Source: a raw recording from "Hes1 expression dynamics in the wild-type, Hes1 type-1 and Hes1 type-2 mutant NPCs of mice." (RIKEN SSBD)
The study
Hes1 represses its own promoter. Knock-in mice with a shortened (type-1, intronless) or lengthened (type-2) Hes1 gene were made to alter the delay in this feedback loop and crossed with luciferase reporter mice. Dissociated embryonic cortical neural progenitor cells (NPCs) were then imaged.

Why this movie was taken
It is the type-2 field (Hes1 coding sequence inserted into exon 1); there is one field per genotype, each filmed on a different day. Cells (E12.5 or E14.5, unknown which) are at 37 C with bFGF and luciferin; no stimulus is recorded. Grey is bioluminescence from a destabilised luciferase under the 2.5 kb Hes1 promoter, reporting promoter activity; cells are visible only while emitting light. 40x oil objective, 580 s exposures, 115 frames 10 min apart, 0 to 19 h; pixel size unknown. Frames are background-subtracted, smoothed and enlarged at fixed contrast (0-33 counts), so brightness cannot be compared between movies and the brightest spots clip. Mottling is noise, momentary specks may be cosmic rays, and a faint ring is inferred to be background glow at the optical field's edge.

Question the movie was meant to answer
How does Hes1 promoter activity behave over time in individual type-2 mutant NPCs?

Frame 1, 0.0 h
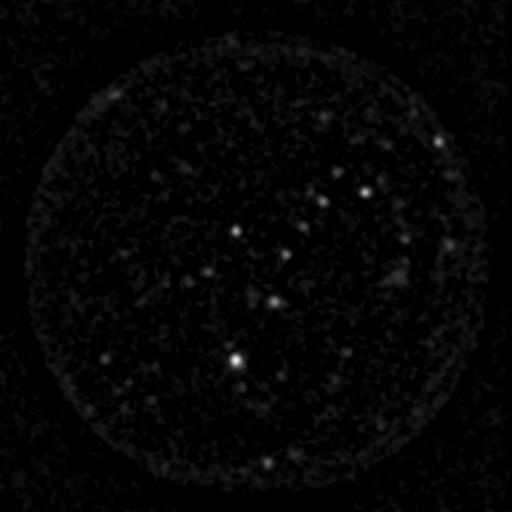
These neural progenitors carry a self-silencing gene. Hes1 protein represses its own promoter, but only after a delay while the gene is transcribed and the RNA is processed, exported and translated. Because Hes1 mRNA and protein are short-lived (about 20 min each in other work), repression then lifts and the cycle restarts, with a period of roughly 2-3 h in wild-type cells. Hes1 also represses proneural genes such as Ascl1 and Neurog2, so its rhythm helps keep progenitors dividing rather than differentiating. The type-2 allele lengthens the gene to alter that delay, and the movie asks whether individual cells still pulse, and how. The luciferase reporter reads the repression exerted by the mutant cells' Hes1, slightly smoothed by luciferase turnover and the nearly 10 min exposure.

At the start, promoter activity differs widely between cells. Around a dozen scattered progenitors emit clearly, one much more strongly than the rest, while others barely exceed noise and any silent cells are invisible. A broad, dim patch among them may be a spread cell or a small group. This spread would fit unsynchronised cells caught at different phases, but also stable differences in promoter activity or reporter output; one time point cannot separate these.

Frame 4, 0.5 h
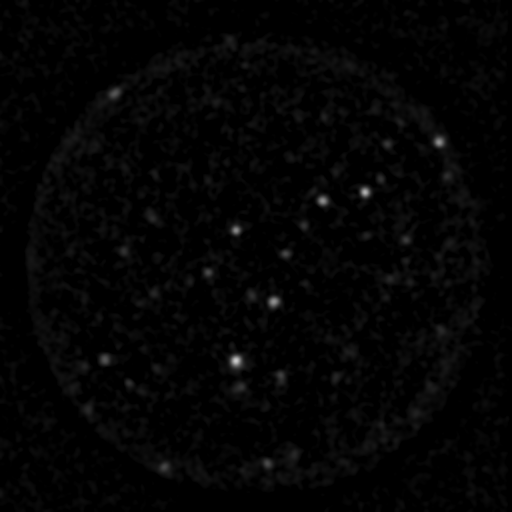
Promoter activity is drifting in opposite directions in different progenitors, so the cells share no common rhythm over this half hour. The broad, dim patch fades step by step to near noise. A compact cell in the central group dims, and a faint one beside the upper bright pair drops out of detection. Meanwhile one of that pair brightens modestly, as do a few cells near the edge of the field. Because neighbours rise while others fall, a change in luciferin supply or detection across the whole field is an unlikely cause.

The fading cells are probably coming under Hes1 repression, with existing reporter mRNA and unstable luciferase then decaying over tens of minutes. In the patch, loss of focus or cell death could look the same. The strongest emitter loses about a fifth of its light but still leads, and most bright cells hold their level and position. Half an hour is well short of the wild-type period, so these drifts could be parts of pulses or irregular fluctuations.

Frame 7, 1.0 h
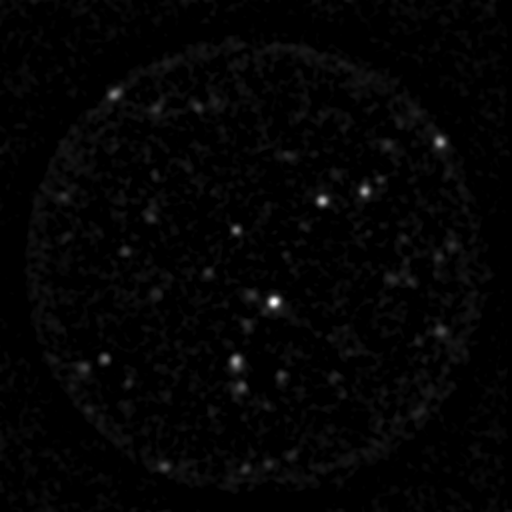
One progenitor in the central group has switched its Hes1 promoter strongly up, probably because its Hes1 protein has fallen low enough to release the promoter and new repressor has yet to catch up. Its light barely changes at first, then climbs over two successive exposures until it overtakes the former leader and clips, so the true height is unknown. A sustained rise in one fixed, compact cell rules out a cosmic ray, though a change in its focus or shape could contribute.

The former leader meanwhile dims gradually, and the compact cell in the central group continues its decline to near noise, as expected if synthesis has slowed and unstable reporter is being lost. This reversal of rank weakens the idea that stable differences between cells explain the initial spread. Most other bright progenitors change little. Whether repression now ends this surge, and how soon, will show if it is a pulse; one rise cannot reveal the type-2 delay.

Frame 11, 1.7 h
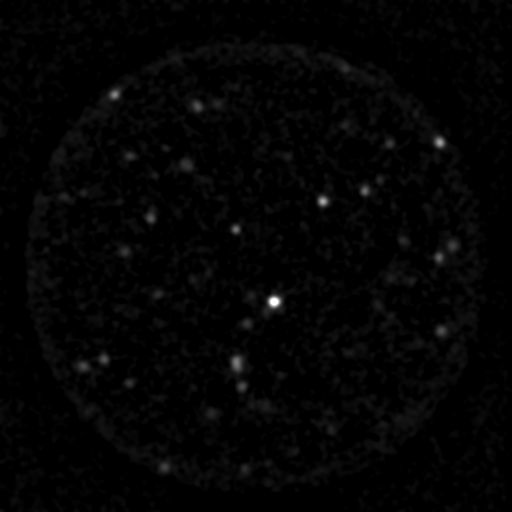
The surging progenitor has not yet come under enough repression to lower its light. It stays the brightest cell and its clipped core widens, which suggests output still rising, though clipping hides the exact course and any early flattening. Its luciferase would also lag the promoter, because reporter mRNA already made keeps being translated, so Hes1 may already be returning unseen.

Elsewhere, fainter progenitors are turning the promoter up without any shared timing. A broad, dim cell in the upper part of the field emerges from noise at about 1.3 h and persists, a neighbour above it brightens gradually, and two cells near one edge also rise. Over the same period, the outer cell of the upper bright pair dims steadily, and faint cells left of and below the surging one sink towards noise. Such slow, opposite drifts fit cells at different phases of independent feedback, but irregular fluctuation or changes in focus remain possible. No cell has yet clearly completed a rise and fall, so type-2 pulsing is still unproven.

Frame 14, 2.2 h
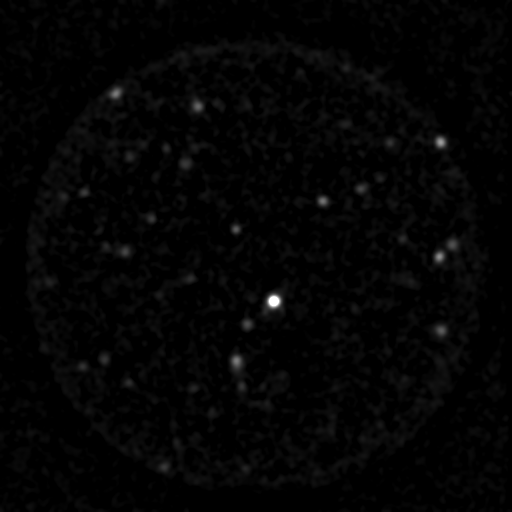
The surging progenitor still has too little effective repression to bring its light down. Its clipped core doubles in area over this half hour, and the unclipped light around it gains about half, so output is still climbing strongly; only the spread of the core hints at slowing towards 2.2 h. The surge has now lasted over an hour. A longer type-2 delay could prolong it, but a rising phase of this length would still fit a wild-type cycle of 2-3 h.

Elsewhere, declines are more common. Both cells of the upper bright pair dim, the outer one continuing its earlier fall, and the lower-left pair and the lowest cell of the central chain also weaken. These cells are probably transcribing less and losing short-lived reporter. Against this trend, one cell near the right edge brightens, a faint cell appears near the left edge by 2.0 h and persists, and the cell diagonally below the surging one gains slightly. These opposite changes still argue against a shared cause, and no clear full pulse has been completed.

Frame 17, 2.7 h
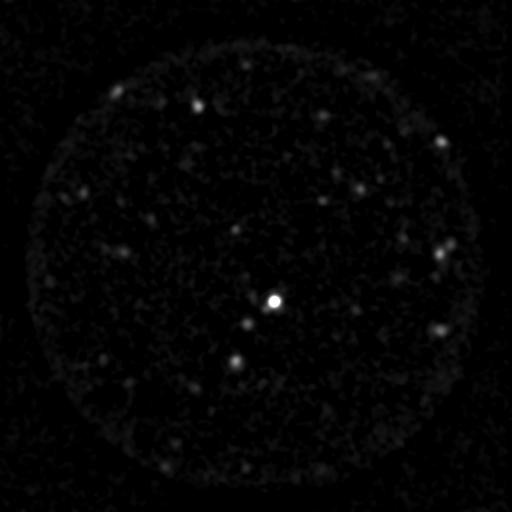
The surging progenitor still has not accumulated enough effective repression to bring its light down. Its clipped core keeps widening slowly and the unclipped light around it gains about a fifth, so output is still rising and no plateau has been reached. A dim extension below it grows clearer from 2.5 h; this may be a neighbouring cell or part of the same cell.

Above and to the right of it, the inner cell of the upper-right pair completes one rise and fall. It had roughly doubled to a peak near 1.3 h, and by 2.7 h it is down to about a quarter of that peak, while its outer neighbour holds. Release of the promoter, then reduced transcription plus rapid reporter loss, would explain a pulse of this length, close to a wild-type cycle. The lowest cell of the central chain and one of the lower-left pair also sink towards noise, continuing their declines.

The compact upper-left cell does the opposite. Rising ever since 1 h, it nearly doubles in this half hour, so its promoter is still being released or increasingly activated. A broad, dim cell below it, probably the one that emerged at 1.3 h, has faded, suggesting one brief rise and fall. None of this establishes a regular rhythm.

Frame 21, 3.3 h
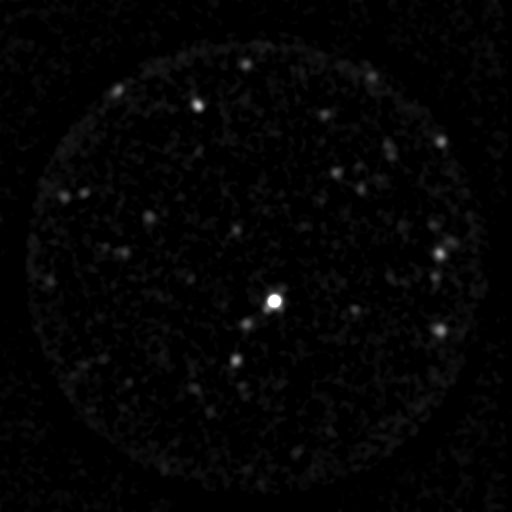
The surging progenitor still escapes effective repression. Its clipped core widens by a further 40% in area, and the unclipped light around it gains about half, so the promoter is still strongly active. Scaled from that surrounding light, its output is now probably about eight times its starting level. About 2.5 h without a visible fall approaches a whole wild-type cycle. Weak or late feedback in the type-2 cell could explain this, but so could unusually strong activation of the promoter, or a reporter that has drifted apart from Hes1 itself; one clipped cell cannot decide.

Three neighbouring progenitors further up and to the right show how independent the dimmer cells are. One brightens gradually, another dims, mostly late, and the third sinks almost to noise. They share medium, so differences in each cell's Hes1 level or promoter activation are more likely than a shared signal. A cell near the top edge and two on the left also gain, while faint cells along the bottom fade. These changes are small, but the compact upper-left cell has climbed without a break since 1 h and is now second brightest, a second sustained rise rather than a short pulse.

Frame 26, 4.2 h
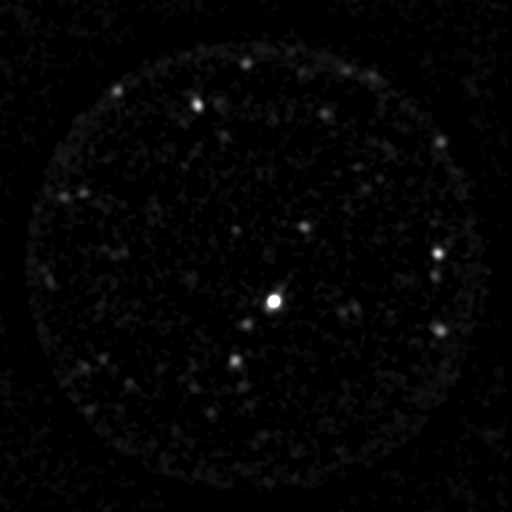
The surging progenitor may at last be coming under repression. Its clipped core narrows slightly by 4.2 h, the first hint of a fall after more than 3 h, though clipping leaves the size of any decline unknown. A thin extension toward the upper right becomes clearer and longer, probably a cell process filled with luciferase, although a dim neighbour could contribute.

Above and to the right of it, another progenitor switches its promoter on, emerging from noise at 3.5 h and brightening steadily, while a cell near the right edge gains and becomes more compact. Meanwhile, the cell that had brightened in the upper-right trio reverses and is nearly lost by 4.2 h, as its two neighbours also fade. Its rise and fall within about 1.5 h resembles a short pulse, as if repression arrived promptly there. Two cells on the left sink toward noise too. So repression seems able to return in some type-2 cells, but timing differs greatly and no regular repeat is shown.

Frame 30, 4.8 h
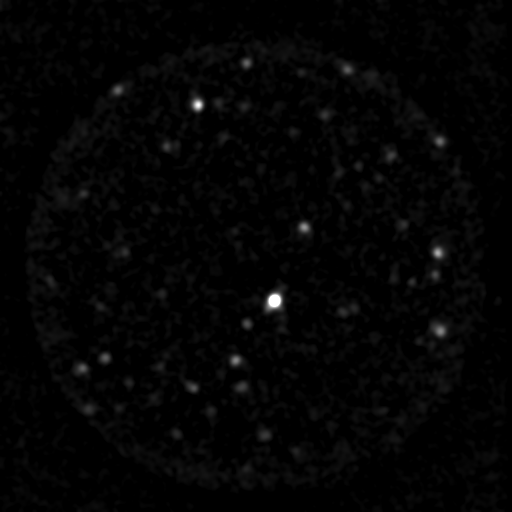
Several progenitors that had gone quiet are turning their Hes1 promoters back on, as expected if repressor has decayed. The lower-left pair, which weakened earlier, brightens steadily. A cell at the bottom of the central chain also recovers, and others nearby rise from near noise, as do one at the upper left and one at the upper right by 4.7 h. A fall followed by recovery fits pulsing better than one-way loss, but it is not a full cycle, and focus could affect such dim cells.

This is not a field-wide rise. The bright cell near the right edge dims, mostly after 4.5 h, and the left-edge pair fades, while the cell above the surging one keeps gaining.

The surging progenitor's clipped core is essentially unchanged, so the repression suggested at 4.2 h is not confirmed. Its thin extension shortens and dims, perhaps a retracting process or one holding less luciferase.

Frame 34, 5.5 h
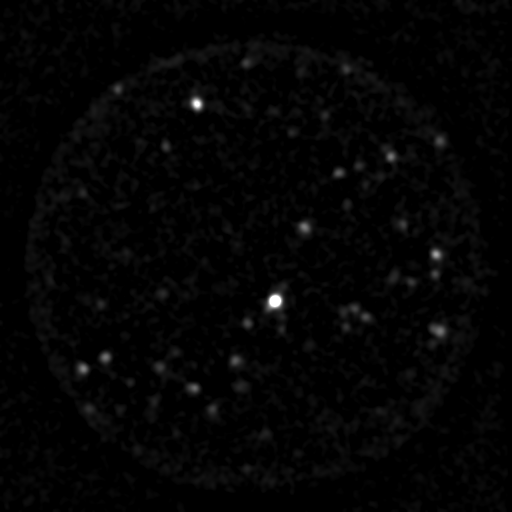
Repression looks to be returning in some progenitors and lifting in others. The cell above and to the right of the surging one, which had climbed since 3.5 h, now dims gradually from a peak near 5.0 h. The same position was lit at the start, faded within the first hour and stayed dark until the recent rise, so this may be one cell falling, recovering and beginning to fall again, at a pace slower than wild type. It is a different cell from the one that faded at 2.7 h nearby. The second fall is still small.

In the upper-right trio, the cell nearest the centre emerges from noise and strengthens through 5.5 h. It stands where a cell pulsed and vanished by 4.2 h, so one promoter has probably been released twice, with peaks about 2.3 h apart. This is the best sign so far of cycling at a near-wild-type pace. The outermost cell becomes brighter and more compact. Another faint cell appears beside a dim pair to the right of the surging cell by 5.0 h and persists. Probably each has lost enough Hes1 to release its promoter. Meanwhile, cells along the top edge and one near the bottom fade, although focus could contribute.

The surging progenitor's clipped core narrows at most marginally, but the light around it falls by roughly 15%, so its output may be slipping after more than 4 h.

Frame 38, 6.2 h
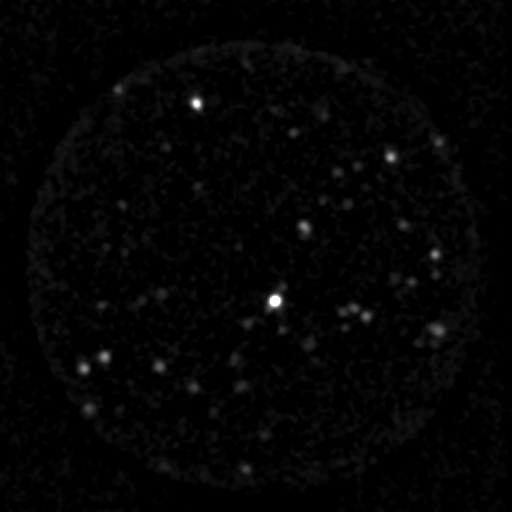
Repression is probably showing in the surging progenitor after about 5 h. Its clipped core and the light around it have declined step by step since about 4.8 h, and the narrowing is now plain, though output is still above the ceiling. The extension beside it condenses into a rounded spot, perhaps a swelling in a process or a separate dim cell.

The innermost cell of the upper-right trio fades after its 5.5 h peak while its outer neighbour brightens. This is the second rise and fall of about 1.5 h at that position, so the surging cell's long episode is not typical of all type-2 cells. Two pulses about 2.3 h apart fit delayed feedback at nearly the wild-type pace, although one interval is not a rhythm.

Three cells in the central chain also fade, while one to their left, another near the lower-left edge and one at the bottom brighten, again without synchrony. The cell above the surging one, which had begun to dim, holds for now and becomes elongated; cell movement, shape change or an overlapping neighbour could explain its form.

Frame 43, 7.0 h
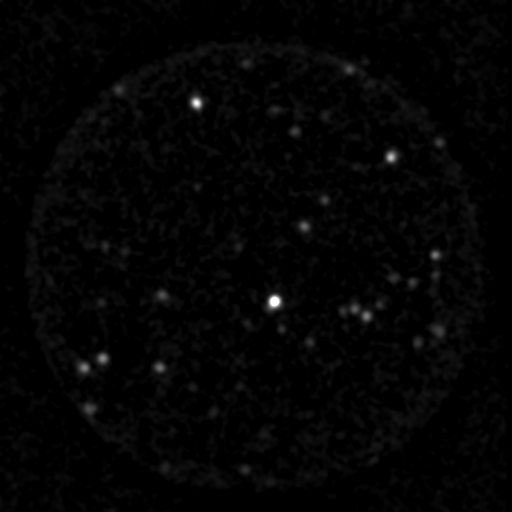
Repression now looks more convincing in the surging progenitor: its clipped core narrows again, extending the decline. Its peak was clipped, but the light around it has fallen to rather less than half its highest level. The spot on its upper-right side fades until it is lost, as a process would if it withdrew or lost luciferase, although a dim neighbour switching off would look the same.

The progenitor above it resumes dimming and is compact again by 6.7 h, though loss of an overlapping neighbour could contribute. Just above that, a cell re-emerges from about 6.3 h at the position that pulsed near 1.3 h and had been dark since about 4 h, as expected if old repressor had decayed and freed the promoter again.

Both inner cells of the upper-right trio sink to near noise while the outer one stays bright, and two cells along the bottom also fade, probably as reporter outlasts transcription only briefly. Against this, a faint cell emerges from 6.5 h beside the group right of the surging cell, next to a brighter member that is still gaining, and one on the left strengthens. Type-2 promoters therefore still switch both ways without shared timing, but no regular period is established.

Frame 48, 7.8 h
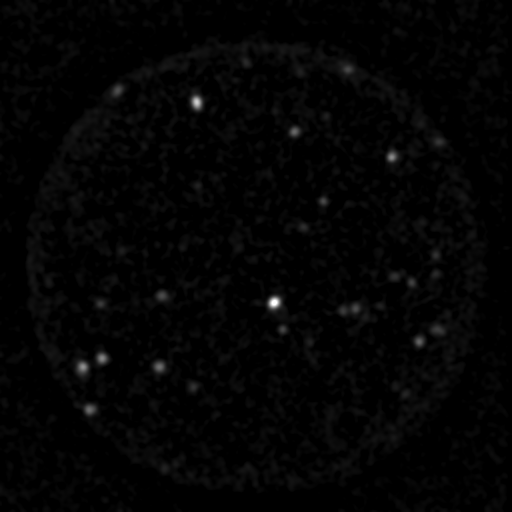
Repression is now taking hold in the surging progenitor: its clipped core shrinks step by step to much less than at 7.0 h. The fall is slow after about 6 h at high output. A cell in the group to its right goes from steady light to near noise between 7.3 and 7.7 h; unless it left focus or died, the reporter can disappear quickly. The surging cell is therefore probably still transcribing, only partly repressed.

The cell above it sinks almost to noise, ending an episode that began at 3.5 h and peaked near 5.0 h. With its early fade and dark interval, this position has gone from lit to dark twice, with lows several hours apart, slower than a wild-type cycle; the longer allele could cause this, but one interval cannot show it. The re-emerged cell just above it is brightest near 7.3-7.5 h, about 6 h after its first peak and much weaker.

A right-edge cell and the bright upper-right one also dim, while a dimmer cell inward of that one, one at the lower right and another at the lower left brighten, still unsynchronised.

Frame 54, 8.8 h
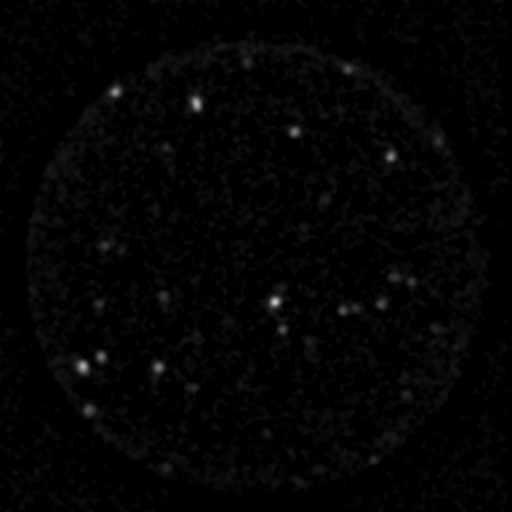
Repression, or at least reduced transcription, has now brought the surging progenitor below the detection ceiling for the first time since about 1 h. Its core stops clipping by 8.5 h, although it remains one of the brightest cells. It spent over 7 h above the ceiling and, judged from the unclipped light around it, nearly 5 h above half its peak, longer than the 2-3 h Hes1 cycle reported in wild-type neural stem cells [PMC4523821]. The lengthened gene may contribute, but one cell cannot show that; stronger activation is also possible.

In the group to its right, the faint outer cell, already visible beside the bright member before that one was lost, dipped near 7.7 h and now brightens from about 8.0 h. This is a neighbour switching on further; the lost cell itself stays dark. The inner neighbour meanwhile dims.

The lower-right cell that had recently brightened sinks to near noise, resembling another short pulse. The cell midway toward the upper right also fades, ending a second, weaker episode at its position. Against these declines, the upper-left edge cell brightens and a faint left-side cell appears from 8.3 h. Pulse duration thus varies widely between cells sharing the same allele, still without synchrony.

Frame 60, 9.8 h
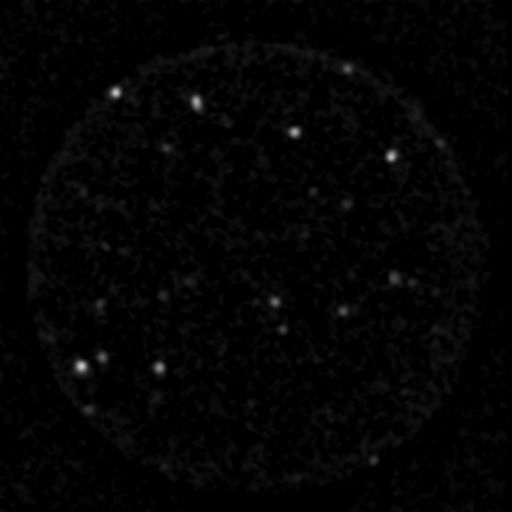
Repression, or another loss of promoter drive, now deepens in the long-surging progenitor. Its light falls to roughly half by about 9.5 h and then declines little, leaving it an ordinary dim cell. Unstable luciferase should vanish faster if synthesis had stopped, so the promoter is probably still partly active. The faint signal above the cell fades with it, as a process of the same cell might, though a neighbour is possible.

The faint cell to its right that brightened from 8.0 h sinks to near noise again by 9.5 h. Its earlier dip near 7.7 h and this loss lie roughly 2 h apart, a possible short cycle, but the first swing was barely above noise. Its neighbour lost at 7.7 h has not come back.

Meanwhile two bright progenitors in the upper right strengthen gradually, and the outer of them is clearly recovering from a dip to about half near 8.3 h. The upper-left edge cell and the brightest lower-left cell strengthen too. A faint cell between the upper-right and right-hand groups appears from 9.2 h and persists. Shared loss of luciferin therefore cannot explain the surging cell's fall.

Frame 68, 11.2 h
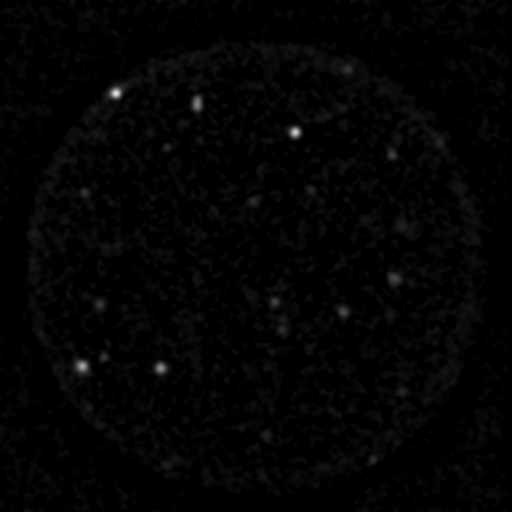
Repression is probably now reaching another strongly active progenitor, the outer bright cell of the upper right. It holds until about 10.0 h, then dims steadily over an hour and ends faint but still detectable. This looks like falling transcription followed by gradual loss of reporter mRNA and luciferase. If it is the cell that dipped at 7.8 h, its two declines are around 3 h apart, though that first dip was only partial. Its inner neighbour moves the other way, brightening and then holding, so the two remain unsynchronised.

The long-surging progenitor dims further, mainly by 10.3 h, then steadies at a low level with no rebound, as weak residual transcription would allow. The faint cell that appeared at 9.2 h is lost by about 10.5 h, resembling a short pulse, while another emerges further inward by about 11.0 h. The brightest lower-left cell and its neighbour also weaken, but the upper-left edge cell gains, again arguing against a field-wide loss of luciferin.

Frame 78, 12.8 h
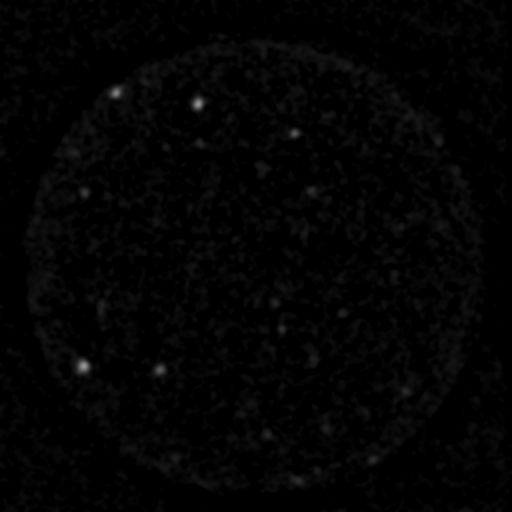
Transcription is falling in another strongly active progenitor, probably as Hes1 repression builds. The inner bright cell of the upper right dims exposure by exposure from 11.2 h to about 12.3 h, then nearly levels off, still visible. So slow and incomplete a loss, with an unstable reporter, suggests the promoter is turned down rather than shut off. Its outer neighbour, already declining from about 10 h, is nearly lost by 12.3 h, so the pair fell about an hour apart.

Declines now predominate: the right-edge cell sinks to near noise, the cell between it and the long-surging one fades, and the surging cell weakens further without a rebound. The inner lower-left cell dims too, and the upper-left edge cell mainly near 12.8 h. A shared loss of luciferin, focus or health could contribute, but cannot explain everything: the outer lower-left cell holds, while the progenitor next to the upper-left edge cell brightens and becomes compact, perhaps by rounding up. Renewed pulsing would argue against general decline.

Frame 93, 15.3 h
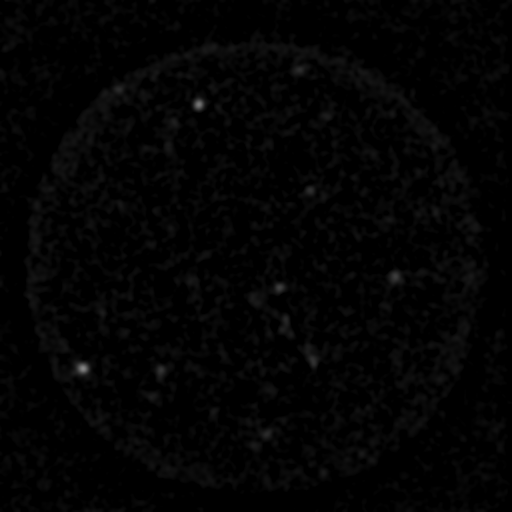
Some progenitors are releasing their Hes1 promoters again, so the declines at 12.8 h were not a uniform failure of the culture. A cell near the right edge re-emerges at about 13.7 h, strengthens until about 14.5 h and then persists, probably the one that had sunk to near noise there. Cells in the central chain also gain, mainly from 14.5 h. A cell at the bottom brightens by 13.3 h, holds to about 14.0 h, then fades, a pulse of about 2 h that suggests prompt repression.

Repression, or lost drive, meanwhile deepens elsewhere. The inner upper-right cell is lost by 13.3 h, so the slow, partial fall I described was followed by near shut-off. The upper-left edge cell fades over about two hours. Its compact neighbour and the outer lower-left cell stay brightest, dimming only modestly: sustained output alongside short pulses. New signals are mostly weak, so gradual loss of luciferin or cell health may still contribute.

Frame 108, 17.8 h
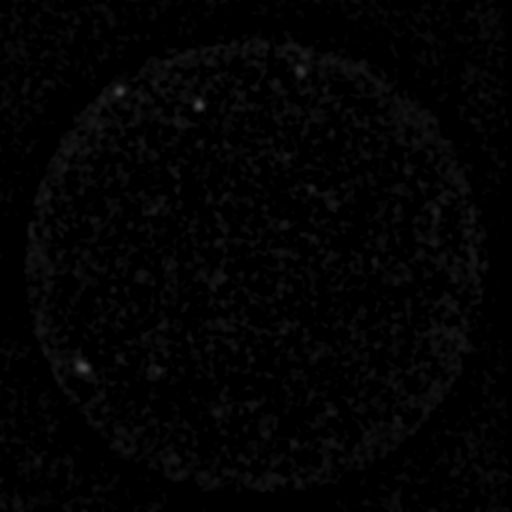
Promoter activity, or the cells' capacity to emit light, is now running down across most of the culture. The central-chain cells that gained from about 14.5 h weaken together, mainly between 15.7 and 16.2 h, and are almost lost by 17.8 h. The re-emerged right-edge cell holds until about 16.7 h, then disappears within roughly an hour, ending an episode of about 3 h. That fits returning Hes1 repression, with short-lived reporter quickly lost. But the sustained emitters, the outer lower-left cell and the compact upper-left one, dim too, so falling luciferin, focus or health probably contributes more than before.

Against complete failure, the upper-left edge cell, which had faded by 15.3 h, clearly strengthens from about 16.7 h and stays bright, as if repressor had decayed and freed its promoter. Some type-2 cells can therefore still reactivate late, though with no shared timing. Dim cells are now too close to noise for silence to prove repression.

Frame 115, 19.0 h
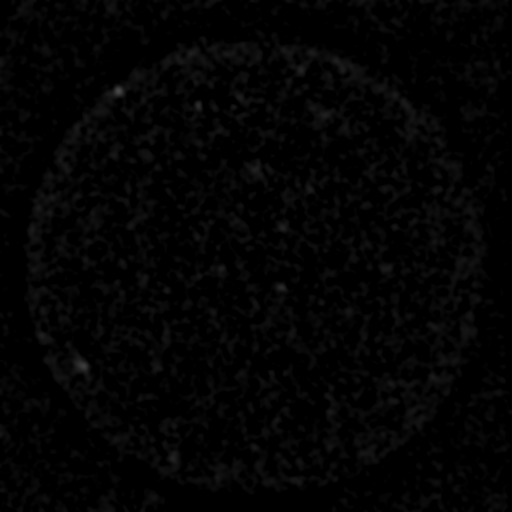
Light is running down further in the two sustained emitters. The compact upper-left progenitor holds until about 18.3 h, then loses almost half its light by 19.0 h, and the outer lower-left cell loses about a third over the same interval. Both remain detectable. Falls of this size are slower than unstable reporter should decay if synthesis had stopped, so transcription is probably turned down rather than off; their shared timing also leaves room for poor health, focus or luciferin. The edge cell beside the compact one holds, so a uniform loss of luciferin is not the whole explanation. A top-edge cell also weakens towards noise.

Three weak signals appear by 18.7 h and persist: a diffuse one in the upper centre, a compact one near the middle and one at the lower left. Probably some cells are still releasing their promoters, although overall output remains low.

Over 19 h, type-2 promoters switched on and off without synchrony. Episodes ranged from about 1.5 h to slow hills lasting most of the recording, such as the compact cell's rise from 1 h to a peak near 6 h and long decline. A few positions lit up repeatedly, two of them with peaks about 2-3 h apart, but none showed a sustained regular rhythm, so the added delay cannot be held responsible from this field alone.

